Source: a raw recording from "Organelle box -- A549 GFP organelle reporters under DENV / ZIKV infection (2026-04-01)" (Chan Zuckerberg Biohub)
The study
Live A549 human lung adenocarcinoma cells, each well carrying one GFP-tagged organelle marker (SEC61B, TOMM20, EEA1 or CLTA), were imaged in 3D on a spinning-disk confocal, uninfected or after adding Dengue or Zika virus, with two replicate wells per condition.

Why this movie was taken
It is one of 17 Zika-condition CLTA fields (wells D5, D6), part of a systematic collection and not chosen for any event. This field is in well D6. Left: GFP-CLTA, a marker for clathrin-coated vesicles, as a maximum projection that may not span the full cell depth, reduced in size and shown at gamma 0.7 with fixed contrast; the brightest parts can saturate. Right: label-free phase, one plane, reconstructed from brightfield. Four frames, at 0, 6, 12 and 18 h after the first; filming began a few hours after virus was added, dose not given. Scale 0.352 µm per pixel. No channel shows which cells are infected. Bleaching, drift and focus are uncorrected, and cells can move, divide or detach unseen between frames. Fields of one well may overlap and are not independent replicates.

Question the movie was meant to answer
In a well given Zika virus, do GFP-CLTA distribution and brightness, cell shape or cell number change over 18 h, and how does this compare with the uninfected and Dengue fields?

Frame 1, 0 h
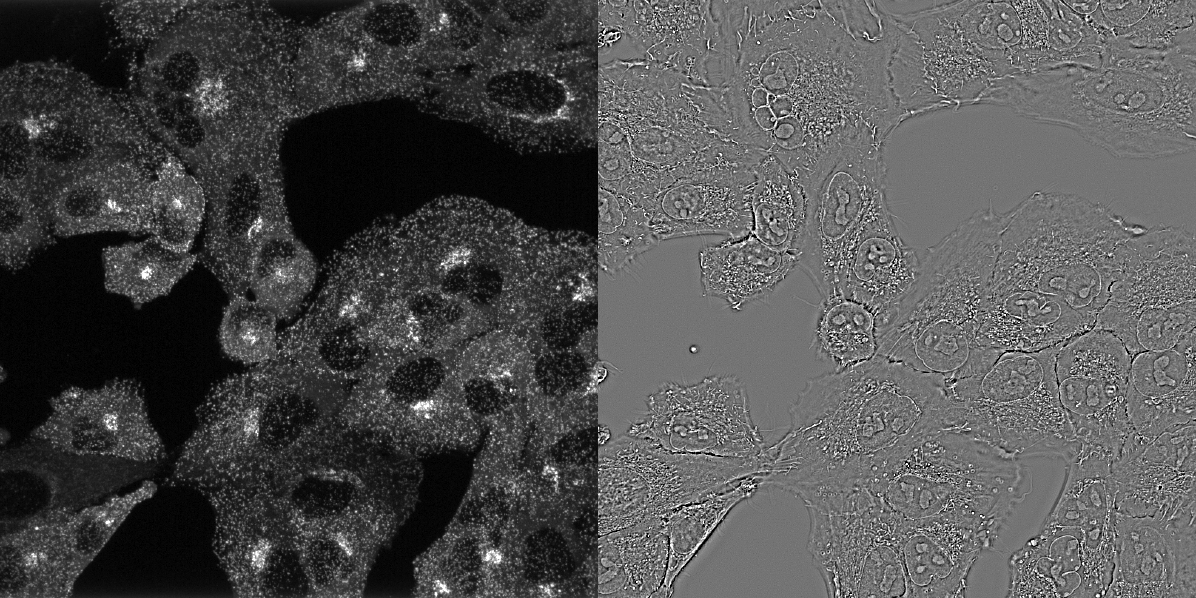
These A549 epithelial cells are running clathrin traffic at two main sites, both reported by GFP-CLTA, the clathrin light chain. Fine puncta scattered across each cell are probably mostly plasma-membrane coated pits and vesicles, with some endosomal coats; the projection cannot separate them. The bright cluster beside most nuclei fits clathrin at the trans-Golgi network and nearby recycling endosomes, where coats sort cargo toward endosomes and lysosomes. Nuclei exclude the marker, so the puncta over them lie above or below.

In other work, Zika virus enters largely by clathrin-mediated endocytosis (PMC7069030, PMC6500006), replicates on remodelled ER and leaves through the Golgi. Filming began hours after virus was added, so much of the first entry may be over; the experiment mainly asks whether later infection alters clathrin organization, cell shape or survival.

For now the cells look largely intact: most are flat and spread in contacting islands, with clear nuclei and nucleoli, and about a fifth of the field is bare substrate. The GFP-dark upper left corner is not bare: phase shows granular cytoplasm there, so a cell without visible reporter fills at least part of it. A few cells are smaller and more compact, yet keep a juxtanuclear cluster. One spread cell at the lower left has weak, diffuse GFP with few puncta, probably low reporter expression. Another, in the upper island, holds a string of round, thin-rimmed compartments beside its nucleus. They exclude GFP as the nucleus does, and some contain a nucleolus-like body, so they are more likely nuclear lobes or micronuclei, perhaps from an earlier faulty mitosis, than vacuoles. Neither trait identifies infection.

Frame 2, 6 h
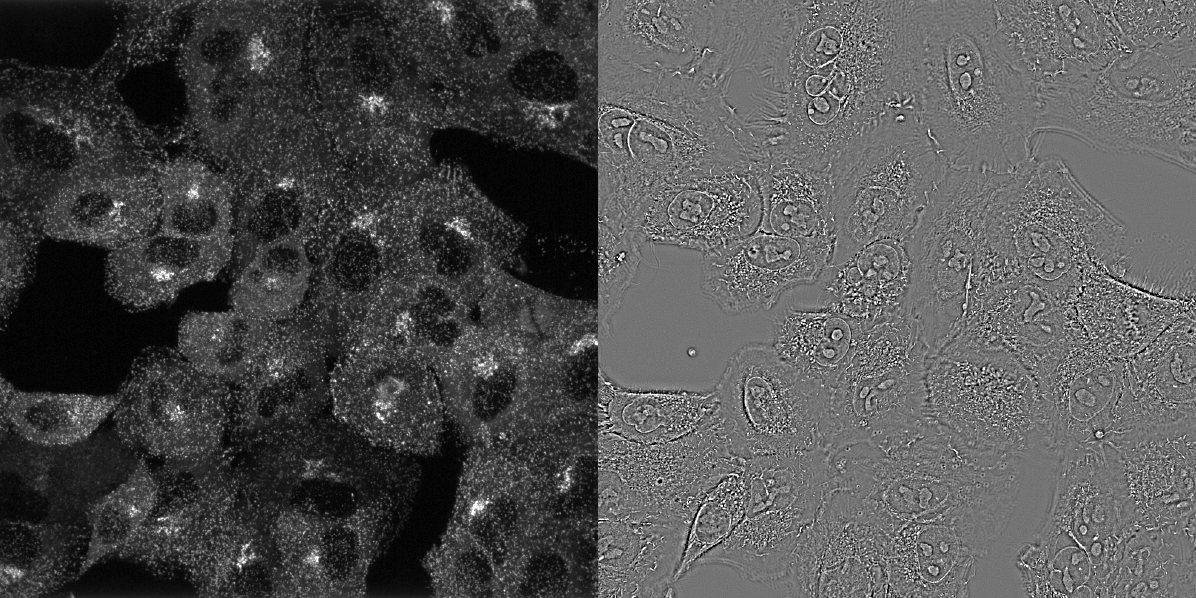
The A549 cells are spreading and migrating into open substrate, so the sheet is closing as motile, adherent epithelium would; bare ground falls from about a fifth to an eighth of the field. The upper and central islands have met across most of the gap that separated them, leaving open ground toward the right, in the left-hand pocket and in smaller gaps below. Within the upper island, movement of neighbours has opened a small new gap. At the right-hand margin one cell's edge carries short parallel rows of GFP-CLTA puncta, perhaps coated pits on membrane along actin-rich ribs or retraction fibres. The compact cells on the left margin have also partly flattened, so their earlier shape was probably not a sign of dying.

Clathrin organization holds: scattered puncta and juxtanuclear clusters persist in most cells. In the lower centre, one rounded-edged cell shows no clear nucleus in either channel, and a faint bar of GFP lies near its central cluster. Clathrin binds mitotic spindles in other work (PMC7875487), so this may be early division, but the remaining cluster makes that uncertain.

The round compartments in the upper cell persist, again with nucleolus-like bodies inside, which favours a lobed or micronucleated nucleus. The dim cell persists too, and phase now shows a nucleus in the GFP-dark upper left corner, confirming a cell without visible reporter. No obvious cytopathic effect appears, though this does not exclude infection.

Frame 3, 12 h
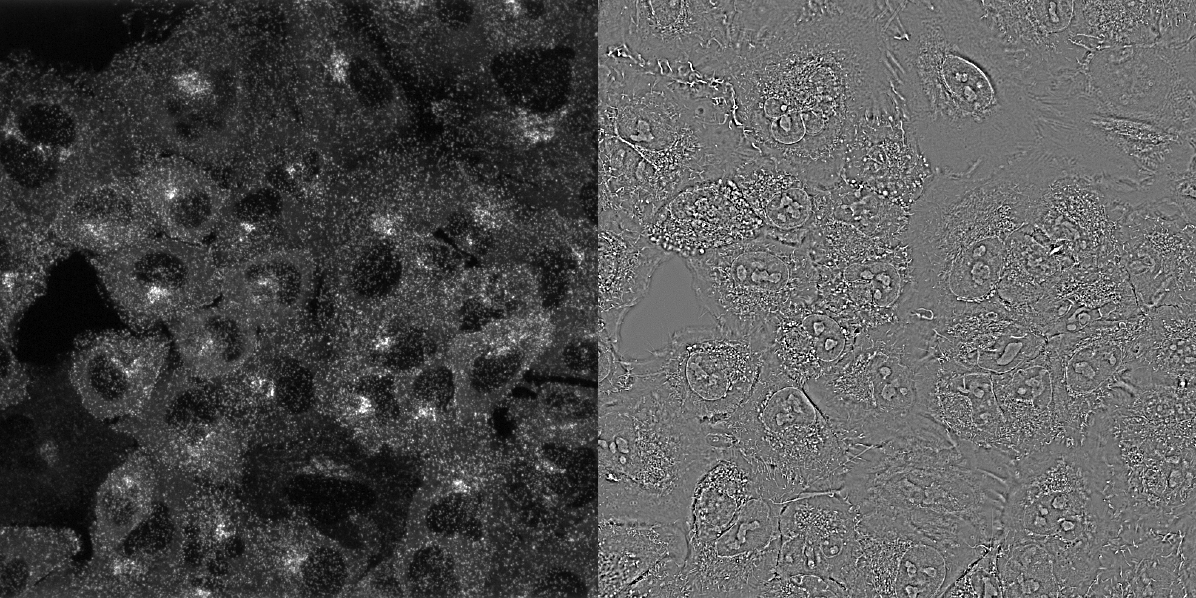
The A549 sheet is approaching confluence, with only a few percent of the field still bare. Cells have spread or moved into the open ground on the right, and the left-hand gap has shrunk to a small pocket. The bright cell that lay along that gap appears to have shifted inward by roughly 20 µm, while the dim cell extended behind it, so contact has not stopped movement. The small gap in the upper island has closed again.

The cell suspected of dividing has probably done so: two smaller cells now sit side by side in its place, each with a nucleus and its own GFP-CLTA cluster, as expected when daughters rebuild their Golgi. The division itself fell between frames.

The dim cell shows a faint central cluster, supporting low reporter expression over lost clathrin organization. In the upper cell several round compartments remain, one with a nucleolus-like body, but granular cytoplasm and the GFP-CLTA cluster now overlie part of the group; such persistence fits nuclear lobes or micronuclei. Several central cells look more granular in phase, one strikingly so, perhaps from vesicles or lipid droplets; crowding, focus or infection could each contribute. Puncta and juxtanuclear clusters persist, with no clear cell loss.

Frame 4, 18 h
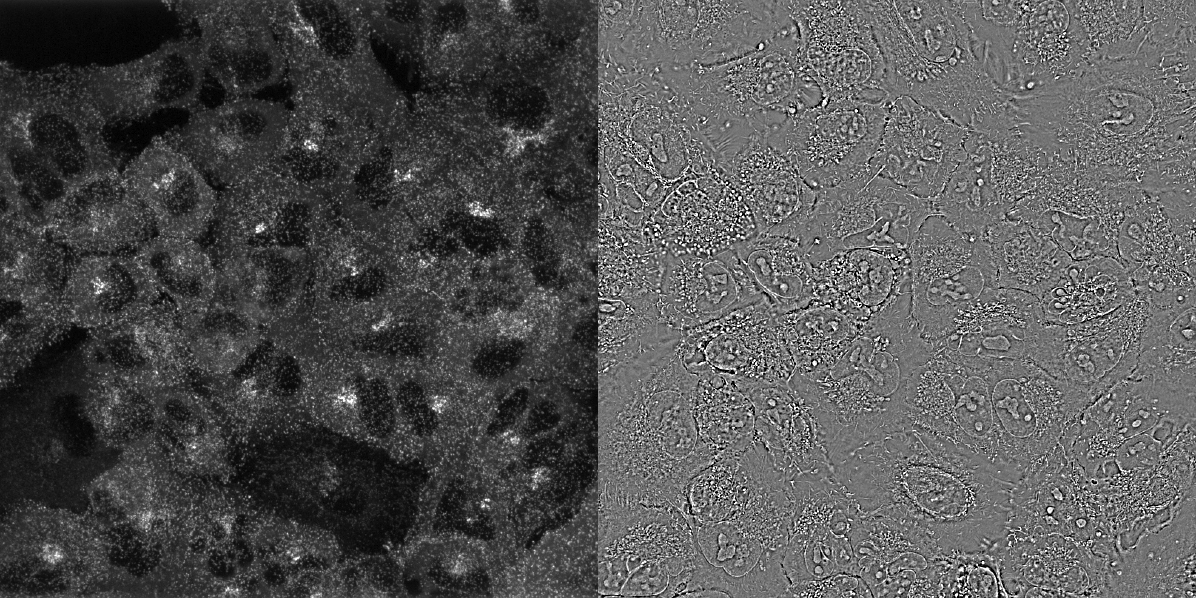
The A549 sheet is now essentially confluent, but cells still exchange neighbours. No clearly bare ground remains in phase: the left-hand pocket is reduced to a GFP-dark strip with ribbed texture, probably covered by a thin extension of the dim cell or its neighbours. A few small GFP-dark patches have appeared in the upper left; some show the same fan-like ribs, so they are more likely thin lamellae of the unlabelled cell, exposed as reporter cells shifted apart, than open substrate. Beside the closed pocket, two cells with separate nuclei and GFP-CLTA signals occupy roughly one earlier cell's place, so another division is possible, but a neighbour moving in would look the same.

Most cells keep puncta and juxtanuclear clusters, so clathrin traffic shows no general collapse. Several compact left-central cells have looser clusters, some beside indented nuclei. In other work Zika replication compartments form beside the nucleus (PMC13517270) and Golgi stacks become hard to find (PMC8435300), but crowding could do this too, and an indented nucleus was already present at 0 h. Toward the right, one cell lacks a single clear nuclear void; round phase-bright bodies lie within an oval outline, with patchy GFP. Vacuoles, which Zika can induce elsewhere (PMC6971992), or a fragmented nucleus could explain this; infection here remains unproven.

Cytoplasm is more granular across the field than before. No widespread rounding or loss is evident by 18 h, and nothing here identifies a change as Zika-specific.

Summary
These A549 cells use clathrin at two sites. Scattered GFP-CLTA puncta are probably mostly plasma-membrane pits and vesicles, with some endosomal coats. The juxtanuclear cluster fits coats at the trans-Golgi network and recycling endosomes.

At 0 h the cells formed islands around bare substrate covering about a fifth of the field. By 6 h the islands had largely met, leaving about an eighth bare; spreading, migration and some division left a few percent at 12 h and almost none at 18 h. A suspected mitotic cell at 6 h was replaced at 12 h by two neighbours, each with a nucleus and cluster; both probably remain at 18 h. The division itself was not seen. A cell without visible reporter occupies the GFP-dark upper left corner: phase shows its cytoplasm at 0 h and its nucleus at 6 h, so not every dark area is bare.

Most cells kept puncta and clusters throughout. Several central cells were more granular at 12 h and the field as a whole at 18 h, when some clusters looked looser. No widespread rounding or death appeared.

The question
This movie answers partly. Between 0 and 18 h, GFP-CLTA distribution kept its two sites, and median cell brightness barely changed. Punctum contrast fell by about 13%, and the share of cell area in bright clusters by a little over half. Two uninfected fields lost about 16% and 50-60%, so this fading is not evidence for Zika; bleaching, focus or thickening cells could cause it. One Dengue field lost more cluster area, about 80%, but one field proves nothing. Cell shape changed from spread islands to a crowded sheet, and nuclei rose from roughly 35 to 50 by eye, through division and probably immigration. Uninfected fields filled in too. Phase granularity rose about 15-25% in three Zika-well fields and the Dengue field, against a fall in one uninfected field and a rise of about 8% in the other. That difference is worth testing, but fields are few, and focus and crowding differ. Infection is unmarked, so nothing can be assigned to Zika in single cells.

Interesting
1. A flat lower-centre cell with weak cytoplasmic GFP-CLTA has a clear juxtanuclear arc at 0 h, a less contrasted one at 6-12 h and only a faint diffuse patch at 18 h, while remaining attached. Reporter loss, flattening, focus or Golgi dispersal could explain this; its identity is likely but not certain. Frequent imaging with a Golgi marker and endogenous clathrin staining would separate these.

2. Round compartments sit beside a nucleus at 0-12 h in one upper cell. They exclude GFP as the nucleus does and some hold nucleolus-like bodies, so nuclear lobes or micronuclei are likelier than vacuoles; confidence is moderate. At 18 h a cell toward the right instead shows phase-bright bodies and no single nuclear void, which could be vacuoles or a fragmented nucleus; confidence is low. DNA, lamin, ER and endolysosomal markers plus viral antigen staining would identify both and test a Zika link.

3. At 6 h one cell margin carries parallel rows of puncta. The pattern is clear, but its cause is a guess: coats along actin ribs, retraction fibres or adhesions. Fast TIRF imaging with actin, AP2 and adhesion markers would show whether these are dynamic pits or stable coats.

